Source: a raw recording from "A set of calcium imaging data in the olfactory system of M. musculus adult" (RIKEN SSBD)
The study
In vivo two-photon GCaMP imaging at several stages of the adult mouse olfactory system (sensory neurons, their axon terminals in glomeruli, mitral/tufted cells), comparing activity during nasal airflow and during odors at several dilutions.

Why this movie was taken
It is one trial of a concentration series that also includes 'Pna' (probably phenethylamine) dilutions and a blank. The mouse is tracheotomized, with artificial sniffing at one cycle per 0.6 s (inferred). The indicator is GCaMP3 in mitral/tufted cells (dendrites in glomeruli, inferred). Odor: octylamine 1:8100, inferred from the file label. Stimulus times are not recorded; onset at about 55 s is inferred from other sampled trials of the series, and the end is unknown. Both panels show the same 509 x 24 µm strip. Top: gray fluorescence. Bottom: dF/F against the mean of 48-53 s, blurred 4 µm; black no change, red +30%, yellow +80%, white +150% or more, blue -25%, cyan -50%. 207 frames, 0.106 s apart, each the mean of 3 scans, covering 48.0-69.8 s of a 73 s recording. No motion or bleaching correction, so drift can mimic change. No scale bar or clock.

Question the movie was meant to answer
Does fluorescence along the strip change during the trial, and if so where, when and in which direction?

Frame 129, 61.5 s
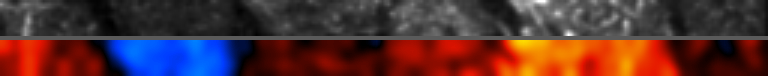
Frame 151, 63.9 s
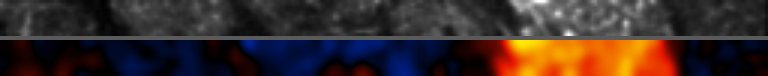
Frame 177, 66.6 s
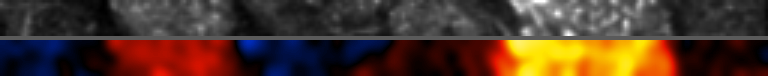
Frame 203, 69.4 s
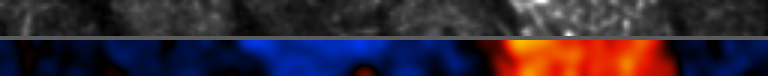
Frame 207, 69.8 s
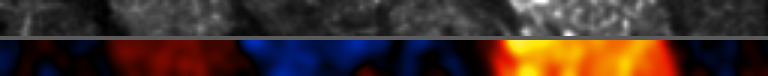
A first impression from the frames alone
The strongest responder stays on a non-decaying, airflow-modulated plateau after the others return. Seen: after the joint fall near 61.5 s, this tuft does not decline. It cycles between about +40% and +70-75% to the end, and same-phase frames at 66-69 s look at least as bright as those at 62-63 s. Earlier notes record a return to baseline within about two seconds in 'Pna' trials that peak as high, so indicator decay is not enough. Inference: a washing-out residue should fall over 8 s, so the flat level suggests high-affinity saturation by residual amine, slow unbinding from the receptor, a sensory after-response, or persistent activity within the glomerulus that each airflow pulse refreshes.

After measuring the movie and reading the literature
One glomerulus stays active after odor ends
In the one octylamine trial available, one patch of mouse olfactory bulb output stayed about 54% brighter for at least 8 seconds after the odor seemed to end, pulsing with each artificial sniff while its excited neighbours returned to baseline; leftover odor is the likeliest but untested cause.

The limit comes first: this is one octylamine trial in one mouse, and no test of cause (valve or odor record, repeat, other octylamine dilution, sensory-terminal imaging) can be run here. What is seen is solid; the mechanism is untested.

Of four glomerular regions that brightened with dilute octylamine, one does not return. The coarse-textured glomerulus falls near 61.5 s from about +74% to +54% and stays level to 69.8 s. Its cycle averages have no measurable slope; a decay to zero would need a time constant above about 77 s. Two excited neighbours reach baseline by about 63 s.

Processing does not explain it. Three-scan averaging, 4 micrometre blur and the 48-53 s baseline act alike on all glomeruli, and the unblurred-scale gray panel shows the same course. Tissue does not shift, and the extra light repeats the odor pattern (r = 0.97). The excerpt stops at 69.8 s, so the end of the plateau is unseen. Indicator decay fails: in Pna 1:900 the same glomerulus goes from +0.66 to below baseline in under two seconds.

The plateau pulses with the artificial sniff, 0.34-0.35 peak-to-peak against 0.06 before odor and 0.30 during it. Ordinary airflow modulation is therefore too small; something left by octylamine makes each cycle effective. The pulses also shift later by about 32 degrees, or 50 ms, at offset, robust to the clock used. This cannot be read as weaker drive: in the Pna series weaker odor is not later. I withdraw that argument.

Leftover or leaking octylamine acting on a very sensitive receptor remains the best account, at about even odds. The blank favours carry-over or impure air, because this glomerulus and its octylamine-responsive neighbours rise there too. Against it, the level does not wash out, whereas a Pna 1:100 tail in another glomerulus decays with a time constant near 4.5 s, and the next-numbered trial shows no leftover pulsing. A lasting receptor state or constant low delivery would fit the flatness equally well or better. Persistence made within the bulb is less likely, since similar Pna drive leaves none. The first reader's list of causes stands, but the flatness does not choose among them.

None of four other movies shows the plateau; none used octylamine. The record has no paper. The nearest opened work reports glutamate signals that return slowly after odor (PMC8059884), and amine carry-over is a recognised hazard. What is left as new is one flat, sniff-pulsed example, and two closer papers by title could not be read.

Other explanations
1. Sensory after-response (about 23%): slow unbinding or lasting transduction read out by airflow. For: flat level, one glomerulus, strong pulsing, changed pulse timing. Against: no measurement here separates it from residue.
2. Odor still delivered at a lower constant level, or valve only partly closed (about 15%). For: a step to a constant level is the simplest form of constant input. Against: E falls at similar times in the other movies (half-fall 61.5 s here; 62.1, 62.0, 61.8, 62.6 s in blank, Pna 100, 300, 900) and then reaches baseline or below. No valve record.
3. Persistent activity within the glomerulus or bulb (about 10%). For: persistent mitral discharge is cited in the literature; altered B and C after offset would also fit a circuit change. Against: E driven to a similar level by Pna 1:900 just before offset does not persist, so persistence follows the odor.
4. Indicator decay, drift, focus or display saturation (about 2%). Against: checks.

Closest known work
Nearest opened: PMC8059884 (passages): glutamate signals on mitral/tufted dendrites include 'prolonged increases that returned slowly to baseline after odorant offset'. Same: after-response in glomerular input outlasting odor. Differs: slow return, other odors and sensor. Left as new: only that this one trial shows a flat, strongly sniff-pulsed level in one glomerulus with changed pulse timing.
PMC6056506 (opened, passages): amine thresholds; methods guard against residual amine by purging, long intervals and one odor per day. No plateau in the passages read.
PMC9352350 (opened, passages): sensitive, selective dorsal glomeruli for amines; washing against adsorption. No persistent response in the passages read.
PMC3610170 (opened, passages): mitral/tufted GCaMP2 glomerular signals follow sniffs and sniff bursts can mimic offset responses; here the rhythm stays regular.
PMC5719977 (opened) and PMC6826284 (opened): nothing on a plateau or washout in the passages returned.
PMC3761593 (Patterson et al. 2013, odor afterimage; not in the open collection) and Matsumoto et al. 2009 (persistent mitral discharge; citation only): nearest by title, not read, so untested leads that could remove the remaining novelty.

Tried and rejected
Rejected as causes: indicator kinetics, drift, repeated frames, display saturation. Rejected as evidence: (a) later pulses mean lower concentration; the Pna series goes slightly the other way. (b) Progressive phase drift within the plateau; 1.8 +/- 0.6 deg/s while D drifts -3.2 +/- 1.0 in the same fit, and it depends on the clock. (c) Statement that all three Pna trials are equal controls; by offset Pna 1:100 had fallen to +0.23, so only 1:300 and mainly 1:900 are close matches. Absolute baselines cannot be compared between movies because the display scale may differ (inference from baselines more than twice as bright in the blank). E also declines slightly before odor (+0.05 to -0.05 over 48-54.6 s), opposite to the plateau. One call failed on a software argument and was redone. Searches ran out at a check.

